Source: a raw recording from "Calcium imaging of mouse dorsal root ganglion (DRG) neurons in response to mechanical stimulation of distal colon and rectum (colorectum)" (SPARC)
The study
The authors image whole dorsal root ganglia (DRGs, T12 to S1) kept ex vivo in warm Krebs solution and still connected to the mouse colorectum. They apply distension, mucosal shear and then chemicals to the colorectum, to characterise the sensitivity of colorectal sensory neurons and map where they lie.

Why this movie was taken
It is one of many recordings made across ganglia, mice and stimuli, not chosen for what it shows. It films the L5 DRG of mouse 20200130 (female, 15.7 weeks, saline group). The stimulus, read from the file name, is mucosal shear: fluid flow along the colorectal lining (20-30 ml/min in the record). VGLUT2 sensory neurons express GCaMP6f, brighter when calcium rises; only a small share serve the colon. Top: widefield fluorescence, reduced in size. Bottom: the same field aligned, showing each spot's rise over baseline relative to its surroundings (black none, white 4%), lightly smoothed. It hides field-wide changes; focus shifts, movement or debris can light it up, and rings or crescents are probably dust. 175 frames, 0 to 34.8 s; one frame in 12 kept, so brief events can be missed. The record's frame rate and pixel size do not fit this file. Stimulus onset and scale are unknown.

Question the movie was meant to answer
Does calcium change in any L5 neurons during colorectal mucosal shear and, if so, where and when?

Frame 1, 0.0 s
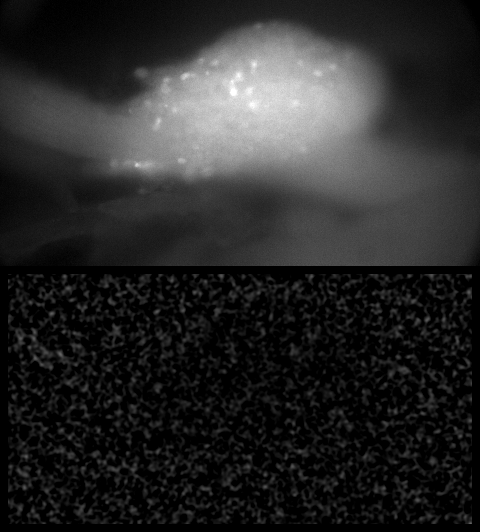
The L5 dorsal root ganglion is a swelling on a sensory nerve, packed with the cell bodies of pseudounipolar neurons. Each neuron sends one axon branch to the periphery and another toward the spinal cord, seen here as the paler trunks leaving the ganglion at both ends. When a peripheral ending is stimulated, spikes travel along the axon and can invade the soma, where voltage-gated channels admit calcium and brighten GCaMP6f. Mucosal shear asks whether fluid dragging across the colorectal lining excites any of these cells. In mice, colorectal afferents are known to concentrate in thoracolumbar and lumbosacral ganglia on either side of L5, which mainly serves the hindlimb, so responders here may be few or absent.

The ganglion shows no clear soma-sized calcium rise at this moment. Dozens of somata stand out over the diffuse glow of deeper, out-of-focus cells, but this is standing brightness: strong GCaMP6f expression, high resting calcium or perhaps unhealthy cells could all produce it. The change map holds only fine noise over these same cells. A faint streak along one nerve trunk's margin lies away from the somata and is probably slight movement or dust. Whether shear has begun is unknown.

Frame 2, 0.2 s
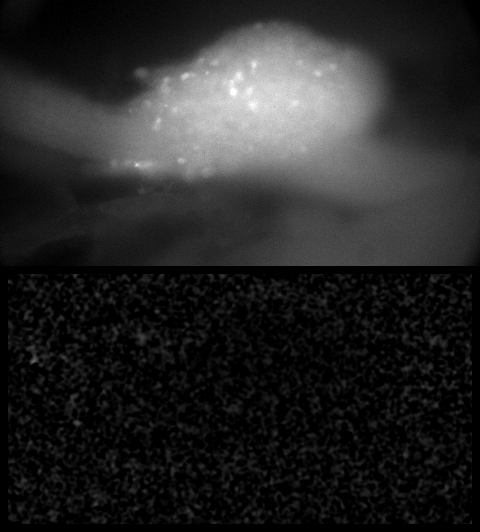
The L5 neurons remain essentially quiet over this fifth of a second, with no soma showing a calcium rise that clearly exceeds the flicker between frames. The brightest cell bodies keep the same positions and relative brightness, which fits standing GCaMP6f signal better than a fresh burst of firing.

One outlying soma, on the ganglion's margin beside the nerve trunk, coincides with a very faint patch in the change map. A few spikes could probably produce so small a calcium signal, but so could a slight shift of this isolated bright cell against its dark surroundings, so it counts as a response only if it persists or grows. The nerve trunk's streak has broken up into small specks along its edges, supporting movement or dust over axonal calcium. Since the onset of shear is unknown, this quiet interval cannot tell us whether these cells are insensitive to it.

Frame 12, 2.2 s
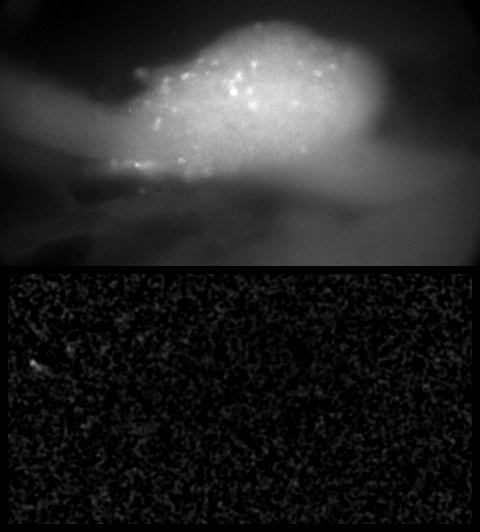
The L5 neurons still give no convincing calcium response through 2.2 s. The somata within the ganglion hold their positions and relative brightness, and none shows a soma-sized rise that builds. The outlying marginal soma keeps a faint excess of about half a percent that wavers without growing. A spike should instead give a sharp rise and a decay, so slow bleaching or a small difference in focus explains this excess better.

The strongest change lies outside the somata. At 1.4 s a compact spot flares over the nerve trunk, while weak patches appear in the dark bath beside the outlying soma and over tissue outside the ganglion. The trunk's spot is a short comet shape at 2.2 s, much sharper than the blurred trunk beneath it. Axons carrying a volley would more likely brighten diffusely along their bundle and would not light cell-free bath, so this is probably optical, from debris, moving fluid or slight local movement.

If shear has already begun, it has not visibly recruited these somata. Sparse spiking could still add too little somatic calcium to detect here.

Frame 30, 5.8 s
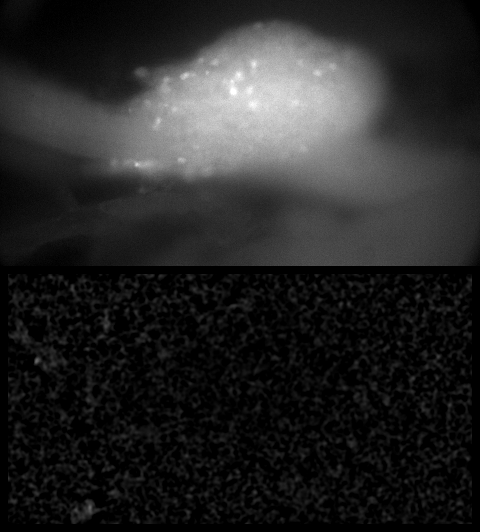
The L5 neurons remain quiet through 5.8 s. No soma shows a sharp calcium rise that lasts from one sampled frame to the next, and the brightest cells keep their relative brightness, so there is still no sign of shear driving spikes into these cell bodies.

The nerve trunk's signal nearly vanishes at 2.8 s, then at 3.4 s flares as bright flanks around a dark band, with patches in the bath beside the outlying soma and over tissue outside the ganglion. Axonal calcium would probably not pair a rise with such a sharp adjacent fall, nor light cell-free bath. The ganglion itself does not shift during this flare, so a nudge of the whole preparation does not explain it either. Local movement of the trunk, debris or refraction in the moving bath remain possible.

The whole field does shift once, at about 5.2 s, by a few percent of a soma's width, and stays there. A second patch over tissue outside the ganglion appears just afterwards, from 5.4 s, and is probably a product of that shift. Perfusion or the start of shear flow might have moved the preparation, but that is a guess and does not date stimulus onset.

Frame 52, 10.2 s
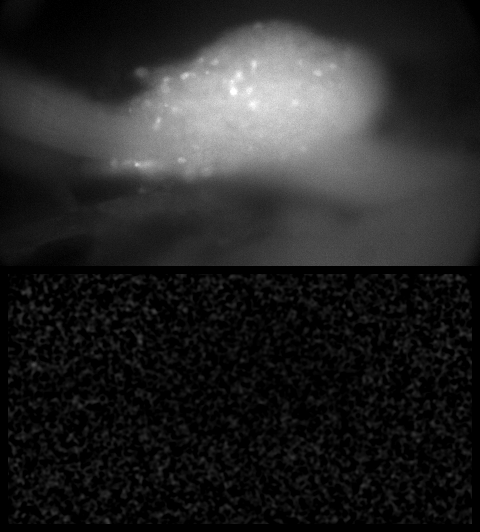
The L5 somata stay at resting calcium as far as this recording can show. None brightens in a way that builds through 10.2 s. Repeated spiking would be expected to stack calcium in a soma; in a similar preparation GCaMP6f separated single spikes up to 4 Hz, whereas at 8 Hz the signal merged into a raised level (PMC6513768). Sustained new firing in the visible cells therefore looks unlikely. Isolated spikes could still be missed, especially where glow from deeper cells dilutes a small fractional rise. A neuron that fired steadily throughout might also be hidden within its own baseline.

The signals outside the somata are weaker but have not stopped. The patch beyond the ganglion is gone by 6.6 s. The trunk's spot returns at 7.4-7.8 s together with a patch in the bath beside the outlying soma, sinks into noise from about 8.0 s, and reappears weakly at 10.0 s. No soma follows any of these, so they give no evidence that shear recruited colorectal afferents here.

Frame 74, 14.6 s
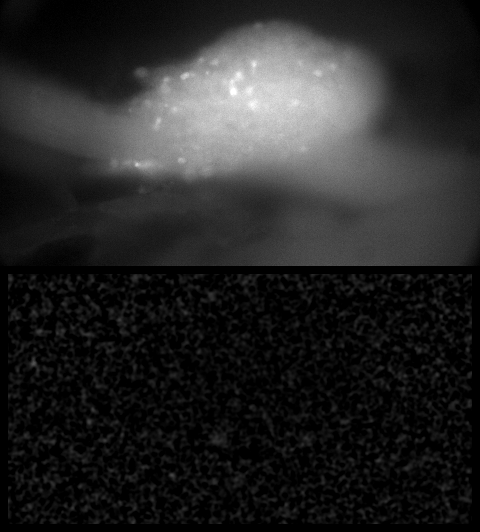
One L5 neuron probably begins to fire near 14 s. A soma-sized patch lights up at the ganglion's edge opposite its domed side, beside a few visible somata. It rises weakly at 13.4-14.0 s, falls back, and then jumps by about 1% within one sampled frame at 14.6 s. This is what an isolated spike or short burst would do: calcium enters through voltage-gated channels almost at once and GCaMP6f then fades over a few hundred milliseconds. The patch is blurred and sits on no sharply resolved cell body, so the neuron is probably out of focus. The field does not shift and the nerve trunk does not flare with it, which argues against movement. With stimulus onset unknown, spontaneous firing is as possible as a response to shear.

Earlier, at 11.0 s, the trunk flared as a branching streak and a compact spot around a dark gap, with patches in the bath beside the outlying soma and over tissue outside the ganglion; these were almost gone by 11.6 s. No soma rose with that flare and the ganglion did not move, so it was probably a local optical disturbance rather than an axonal volley.

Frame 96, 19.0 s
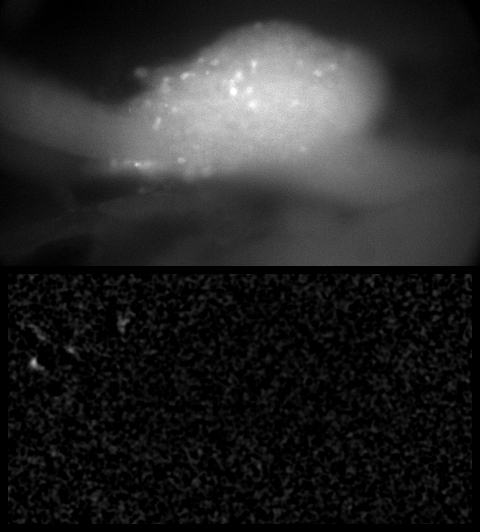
The neuron at the ganglion's edge completes a short calcium transient. Its signal stays about 1% up at 14.8 and 15.0 s, halves by 15.2 s and reaches baseline near 15.4 s. The fast rise and decay within about a second fit GCaMP6f following one spike or a brief burst, and no neighbouring soma follows. In a similar preparation, GCaMP6f resolved single spikes in ganglion cells (PMC6513768). This rise is smaller than the 3% used there to call an activated cell, as expected if out-of-focus glow dilutes it, so it is a probable rather than a certain response. Nothing here ties it to shear.

The nerve trunk's signal is unrelated in time. It returns weakly around 16-17 s, then flares from 18.6 to 19.0 s as a compact spot and broken streaks along the trunk's margin. The bath beside the outlying soma lights up at the same moment, while that cell does not. Pairing with cell-free bath argues against spiking in axons. The ganglion shows no matching shift, so local movement, debris or refraction in moving fluid are likelier than a push on the whole preparation.

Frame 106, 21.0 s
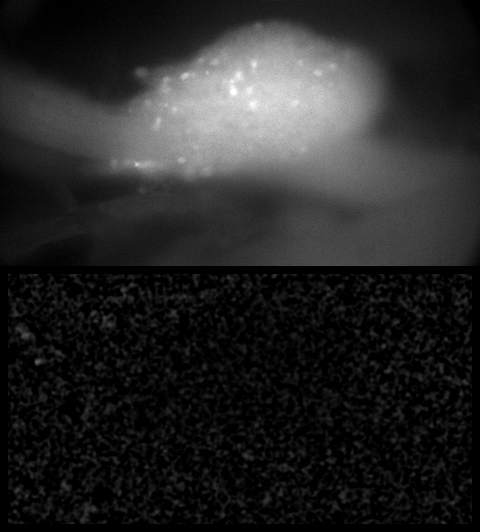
The L5 somata are at resting calcium through 21.0 s, and no cell body brightens in the two seconds after the nerve trunk's latest flare. The neuron at the ganglion's edge is silent too. If that flare had been an axonal volley invading somata in view, I would expect at least one soma to brighten with it and fade over several sampled frames, though spikes in axons whose cell bodies lie deep or out of view could escape detection.

The trunk's compact spot weakens at 19.4 and 19.6 s and is lost in noise by 20.0 s. That decay is slow enough for GCaMP6f to produce, so timing alone cannot exclude calcium. The patch in the dark surroundings near the outlying soma has already gone by 19.4 s; because that site holds no visible cell, a local optical disturbance still explains both better. At 21.0 s weak patches reappear over the trunk and in that dark surround.

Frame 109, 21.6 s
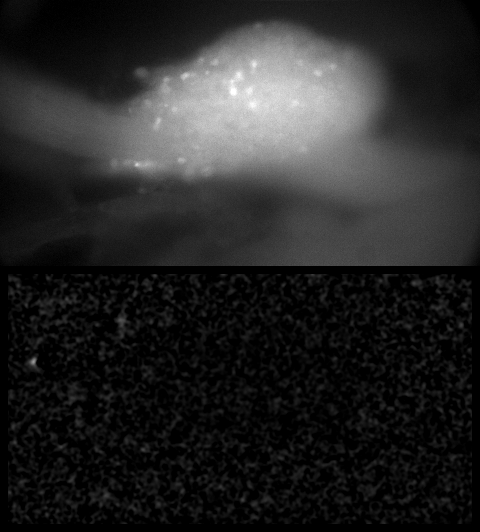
The L5 somata stay at resting calcium through 21.6 s, while the disturbance over the nerve trunk continues in a form that axonal firing explains poorly. The trunk's elongated streak is still present at 21.2 s but gone by 21.4 s. The compact spot instead creeps a short way along the trunk, away from the ganglion, and sharpens into a crescent with a dark gap on its ganglion side. Even slow unmyelinated axons conduct at roughly half a metre per second, so a volley would cross this field within milliseconds, not crawl over 0.6 s.

The faint patch in the dark surround of the outlying soma reappears nearer that cell by 21.6 s, but still off it. The two signals shift in opposite directions and the ganglion itself does not move, so a single push on the preparation cannot explain both. Drifting specks in the bath or local deformation of the trunk seem about equally likely. Neither signal shows shear recruiting a neuron.

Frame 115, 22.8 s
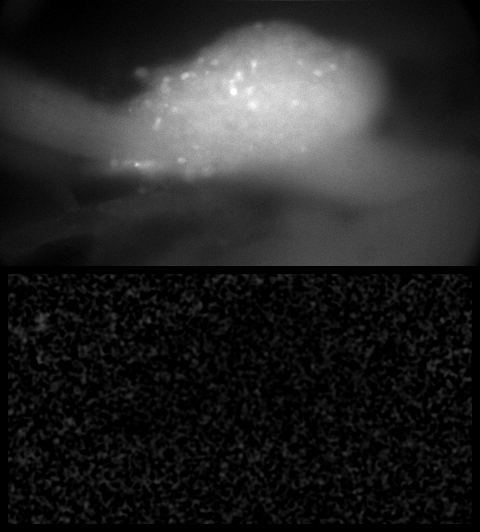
The L5 somata stay at resting calcium through 22.8 s, and the signals outside them now behave more like material drifting in the bath than like neurons firing. The nerve trunk's crescent stays put at 21.8 s, fades at 22.0 s and is close to noise by 22.2 s. The patch off the outlying soma curls into a partial ring at 21.8 s, a shape typical of dust, then is lost by 22.0 s without that cell brightening.

A third, fainter patch in the dark bath beside the trunk, visible from 21.8 s, creeps toward the trunk's margin by 22.8 s. No soma or axon bundle is visible along most of that path, so calcium is a poor explanation. I earlier weighed specks and local tissue deformation about equally; this slow travel through cell-free bath favours specks, perhaps carried by perfusion, although it is barely above noise. It gives no evidence that shear has recruited a neuron.

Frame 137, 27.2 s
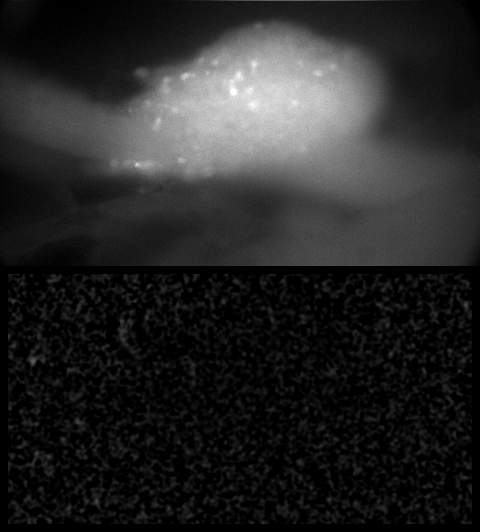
The neuron at the ganglion's edge fires again, probably. At 23.8 s the same place that lit near 14.8 s jumps by about 1.3% within one sampled frame, is still about 1% up at 24.0 s and is close to baseline by 24.2-24.4 s. The trunk is quiet and the field steady at that moment, so movement is a poor explanation. A return to one fixed, soma-sized site with the same fast rise and decay strengthens the case for isolated spikes in a single, out-of-focus neuron. No other cell body joins it, so shear does not visibly recruit a group of neurons here.

The nerve trunk's signal follows its own course: a faint streak at 24.2 s, a compact spot at 25.0 s, then a broader streak with separate spots at 25.8 s, before it weakens. Patches appear near the outlying soma and over tissue outside the ganglion at 25.8 s. Axons in a fixed bundle would not be expected to change shape this way or to involve cell-free bath, so this still looks optical or mechanical. By 27.2 s the field is beginning a slow shift back toward its first position, and a crescent lies in the dark surround beside the outlying soma, not on that cell.

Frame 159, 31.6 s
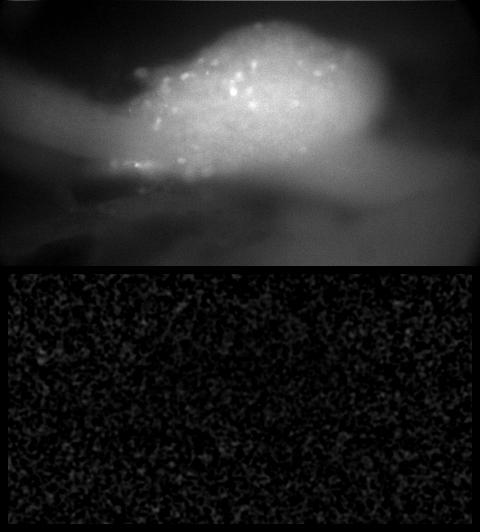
The neuron at the ganglion's edge probably fires once more. At 27.6 s its site rises by about 1.2% within one sampled frame, then decays through 28.2 s to baseline near 28.4 s. This time the trunk flares and the field is finishing a slow shift, so movement could contribute. The place, size and time course match the transients at 14.8 and 23.8 s, when neither occurred, so spiking remains the better reading. Activity is confined to this one cell and is not sustained; whether shear or spontaneous firing drives it cannot be told.

At 28.0 s the nerve trunk shows a compact spot and short streaks around a dark gap, as patches appear beside the outlying soma and over tissue outside the ganglion. These weaken and are mostly lost by 29.4 s. The trunk's spot and the bath patch flare together again at 30.0 s, and the spot alone at 30.8 s, fading by 31.6 s. The trunk's spot keeps returning to nearly the same place, so freely drifting specks cannot be the whole story; an attached particle, a fixed optical flaw or local trunk movement would recur in this way.

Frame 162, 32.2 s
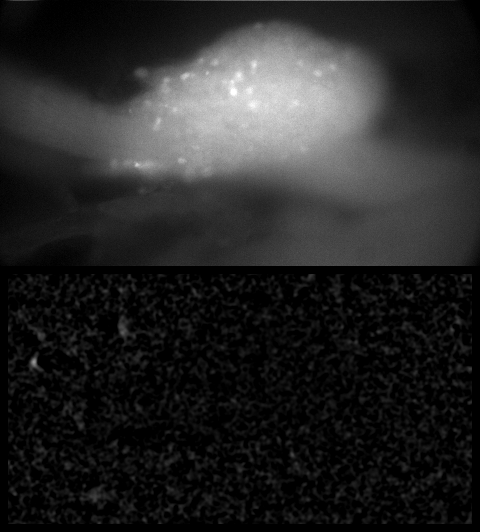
The L5 somata stay at resting calcium through 32.2 s, including the intermittently active neuron at the ganglion's edge, while the disturbance outside the somata returns. The nerve trunk is near noise at 31.8 s. At 32.0 s weak patches appear together over the trunk, in the dark surround of the outlying soma and over tissue outside the ganglion, and at 32.2 s the first two strengthen. No conducting pathway obviously links these three sites, so one shared optical or mechanical cause explains their timing better than spikes do.

The trunk's patch sharpens into a crescent with a dark gap on its ganglion side. The ganglion shows no shift beyond its usual jitter at this moment, so the cause is unlikely to be a push on the whole preparation; local movement or something changing in the light path or bath would fit. The outlying soma itself does not brighten, so nothing here shows shear recruiting a neuron.

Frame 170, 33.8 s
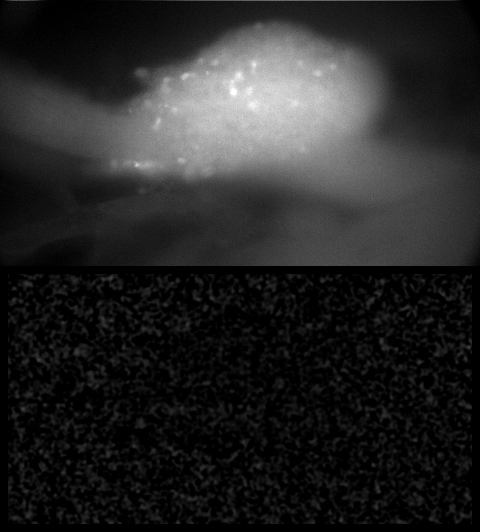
The L5 somata remain at resting calcium through 33.8 s, while the disturbance over the nerve trunk fades. The trunk's spot and the patch in the dark surround of the outlying soma both persist at 32.4 s. The surround patch is lost by 32.8 s, but the trunk's spot fades more gradually, is barely visible at 33.2 s and is in noise by 33.6 s. Calcium clearance in axons could take that long, but the spot's recurrence with patches over cell-free areas still favours an optical or mechanical cause.

From 33.0 s a tiny speck seems to linger near the bright somata at the ganglion's edge, opposite its dome and well away from the neuron that was active earlier. It barely exceeds noise, does not grow, and lacks that neuron's sharp rise and soma-sized spread, so it does not count as a shear response. The earlier active neuron is silent here.

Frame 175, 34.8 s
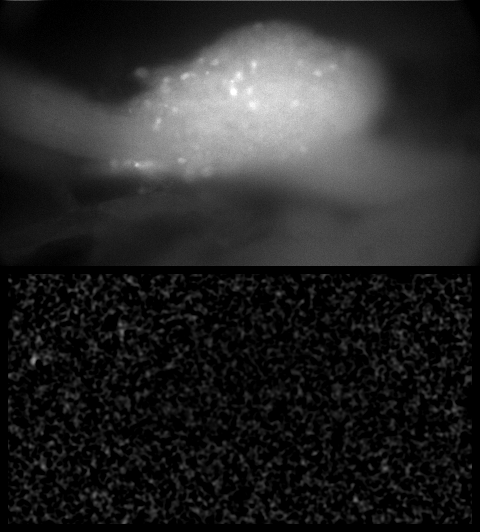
The L5 somata stay at resting calcium to the end of the recording, while the signal over the nerve trunk flickers once more. The trunk's spot returns faintly at 34.0 s, gains a short streak at 34.2 s, weakens by 34.6 s and sharpens at 34.8 s. A patch then appears in the dark surround of the outlying soma, but not on the cell. Noise rises across the whole map in that last frame, so the final strengthening may be partly artefact. The speck near the bright somata at the ganglion's edge is no longer distinguishable, which weakens any reading of it as spiking.

Over 34.8 s, one neuron at the ganglion's edge gave three brief calcium transients, near 14.8, 23.8 and 27.8 s, and perhaps a weaker one near 13.5 s. No other L5 soma shows a convincing response. A single, intermittently firing cell could be a weakly shear-sensitive colorectal afferent or a neuron firing spontaneously, and without stimulus onset the movie cannot separate these. Silence in the rest would follow from few colorectal afferents, shear-insensitive endings, sparse spikes or responders hidden deep in the ganglion.

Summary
The L5 ganglion holds the cell bodies of sensory neurons whose axons run to the periphery and to the spinal cord. When an ending is excited, spikes can invade the soma, open voltage-gated calcium channels and brighten GCaMP6f. One neuron probably did this. At the ganglion's edge opposite its dome, a soma-sized site rose by about 1% within one sampled frame near 14.6, 23.8 and 27.6 s, and faded within about a second each time; a weaker rise came at 13.4-14.0 s. The site is blurred, so the cell is probably out of focus. All other visible somata stayed without sharp rises. Two marginal cells, including the outlying soma, began about half a percent high and sagged over tens of seconds, which fits bleaching or focus better than spikes.

A spot or streak over the nerve trunk also flared repeatedly, most strongly near 1.4, 3.4, 11.0, 19.0, 21.6, 25.0-25.8, 28.0, 30.0 and 32.2 s, often with patches in cell-free bath. Paired bright and dark edges and shared timing across unconnected sites argue against axonal calcium. The ganglion did not shift with these flares. The field's clear shifts were a step at about 5.2 s and a slow return around 26.5-28 s.

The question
Calcium probably changes in one L5 neuron, at the ganglion's edge, near 14.8, 23.8 and 27.8 s. The first two transients came with a steady field and a quiet trunk; the third overlapped a flare and a shift. Whether shear caused them is not answered, because stimulus onset is unknown. The same site also lit once, near 19.2 s, in another shear recording of this ganglion, so the cell fires occasionally across recordings. In earlier work with a similar preparation, only 7 of 791 mechanosensitive colorectal afferents lay in L5 and all were high-threshold distension cells, none shear-sensitive (PMC6513768), which makes a shear response here unlikely but not excluded. Sustained new firing in the other well-resolved somata is unlikely. Sparse spikes, deep cells, rises hidden in the few saturated cell centres and a synchronous change across the field could be missed.

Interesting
1. The edge neuron fires alone and intermittently, with no transient in the first 13 s. Spontaneous firing is one reading, although none of 288 DRG neurons was spontaneously active before injury in one in vivo mouse study (PMC6529466). A shear-driven afferent or injury discharge from dissection are others. I am fairly confident of the calcium and unsure of its cause. Repeating shear with a recorded onset, at this cell's focal plane, would separate them.

2. A neuron on the dome brightened for about two seconds in a probable distension recording of this ganglion, but its site stayed at noise here. This suggests that the map can detect L5 responses and that some L5 cells respond to distension rather than shear. One cell is too few to be sure; alternating the two stimuli while following this cell would test it.

3. The trunk flares at uneven intervals without matching movement of the ganglion. Debris, refraction in the moving bath or local trunk movement could cause this. Gut contraction is less likely if the bath contained nifedipine, as this kind of preparation has used (PMC6513768). I am fairly confident it is not axonal calcium. Stopping the pump and imaging a calcium-independent fluorophore would test it.

